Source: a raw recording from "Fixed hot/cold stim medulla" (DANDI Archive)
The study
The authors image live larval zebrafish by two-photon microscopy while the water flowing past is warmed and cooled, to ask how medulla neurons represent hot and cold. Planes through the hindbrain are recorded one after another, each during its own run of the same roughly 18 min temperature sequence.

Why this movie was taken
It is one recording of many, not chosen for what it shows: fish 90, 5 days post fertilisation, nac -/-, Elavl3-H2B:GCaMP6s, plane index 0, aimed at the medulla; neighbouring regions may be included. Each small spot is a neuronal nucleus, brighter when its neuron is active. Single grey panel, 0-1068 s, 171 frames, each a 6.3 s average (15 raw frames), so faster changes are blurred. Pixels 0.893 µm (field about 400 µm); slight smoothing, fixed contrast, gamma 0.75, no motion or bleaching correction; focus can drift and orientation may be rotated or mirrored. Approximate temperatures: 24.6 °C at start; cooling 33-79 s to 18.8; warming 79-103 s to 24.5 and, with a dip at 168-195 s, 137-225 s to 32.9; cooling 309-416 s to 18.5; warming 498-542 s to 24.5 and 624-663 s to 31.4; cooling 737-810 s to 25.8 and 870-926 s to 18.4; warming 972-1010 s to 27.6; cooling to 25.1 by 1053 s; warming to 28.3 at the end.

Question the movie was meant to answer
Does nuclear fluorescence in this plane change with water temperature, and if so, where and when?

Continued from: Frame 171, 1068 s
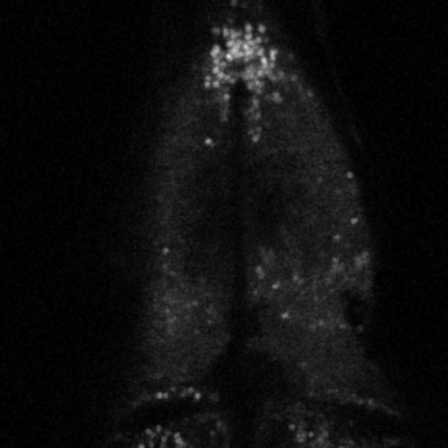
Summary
Skin thermosensory input is known to reach the larval hindbrain, where H2B-GCaMP6s reports neuronal activity with a slow rise and decay. Two lateral groups, probably in the rostral hindbrain, brightened up to twofold in the first cooling (57-82 s) and dimmed on rewarming (107-132 s). They were quiet in hot water, rose about fourfold over that level in the second cooling, peaked near 440 s, adapted by about a quarter through the cold hold, and lost the signal by 540 s. In the third cycle they rose modestly from 804 s, near 26 °C, strongly below 22 °C, and faded by 1011 s. Their signal is mainly graded with cold.

Ventricular-arc, midline-cleft and rostral-rim neurons behaved differently. They were almost silent in the first cooling, massively recruited in the second (346-427 s), and partly recruited in the third, when the cleft neurons barely responded. The caudal cluster was always visible but far from steady: it rose by half, then doubled, in successive coolings, and fell with heating and rewarming. One medial neuron faded in cold and recovered slowly. Repeated focal shifts altered many individual nuclei.

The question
Yes, with limits on single cells. Nuclear fluorescence changes with temperature, most convincingly in the two lateral groups, which rose in three main coolings (82, 402-440, 892-942 s) and fell in three rewarmings (107-132, 521-540, 993-1011 s). Matching lateral neurons in two other larvae given the same sequence also brightened in all three coolings. A uniform indicator effect is unlikely: the diffuse medulla changes far less, one medial nucleus does the reverse, and cleft neurons differ about fivefold between two periods at the same cold temperature. The caudal cluster follows the cold too, so it is no stable reference. Sustained heat activation is not established. In a deeper-set recording of this fish, heating moved the focus to a quite different level, so displacement linked to temperature leaves single-cell responses and the caudal rows uncertain.

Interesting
1. The lateral groups act mainly as graded cold detectors. Near 26 and 28 °C they show similar levels whether reached by cooling (785-804 s) or warming (1005-1011 s), and at 25 °C after heat (842-867 s) they are only a fifth to a third above the plateau after cold (578-622 s). Moderately sure; a small history effect remains possible. Test: reach identical temperatures from hot and cold, with long holds, under volumetric imaging.

2. Arc, cleft and rim neurons depend on thermal history. They respond strongly to an uninterrupted fall from 32 to 18.5 °C, starting in still-warm water, and weakly or not at all to 6 °C steps ending equally cold; cleft signal then halves during the cold hold. They might signal relief from heat or the size of the fall, with adaptation. Moderately sure: the same nuclei brighten in place, and ventricular-edge neurons in another larva also respond mainly to the second cooling. Test: vary drop size and starting temperature, randomise order, and use red-reference z-stacks.

3. The cavity-side medial neuron fades in all three coolings, holding until the water falls below about 24 °C the last time, and recovers late (559-647 s). Cold may withdraw tonic drive or recruit lasting inhibition. Moderately sure for one cell, since it could leave the plane; its first return was partly a sudden step after a movement. Test: add a calcium-insensitive nuclear red marker, record electrically, and block glycine and GABA receptors.

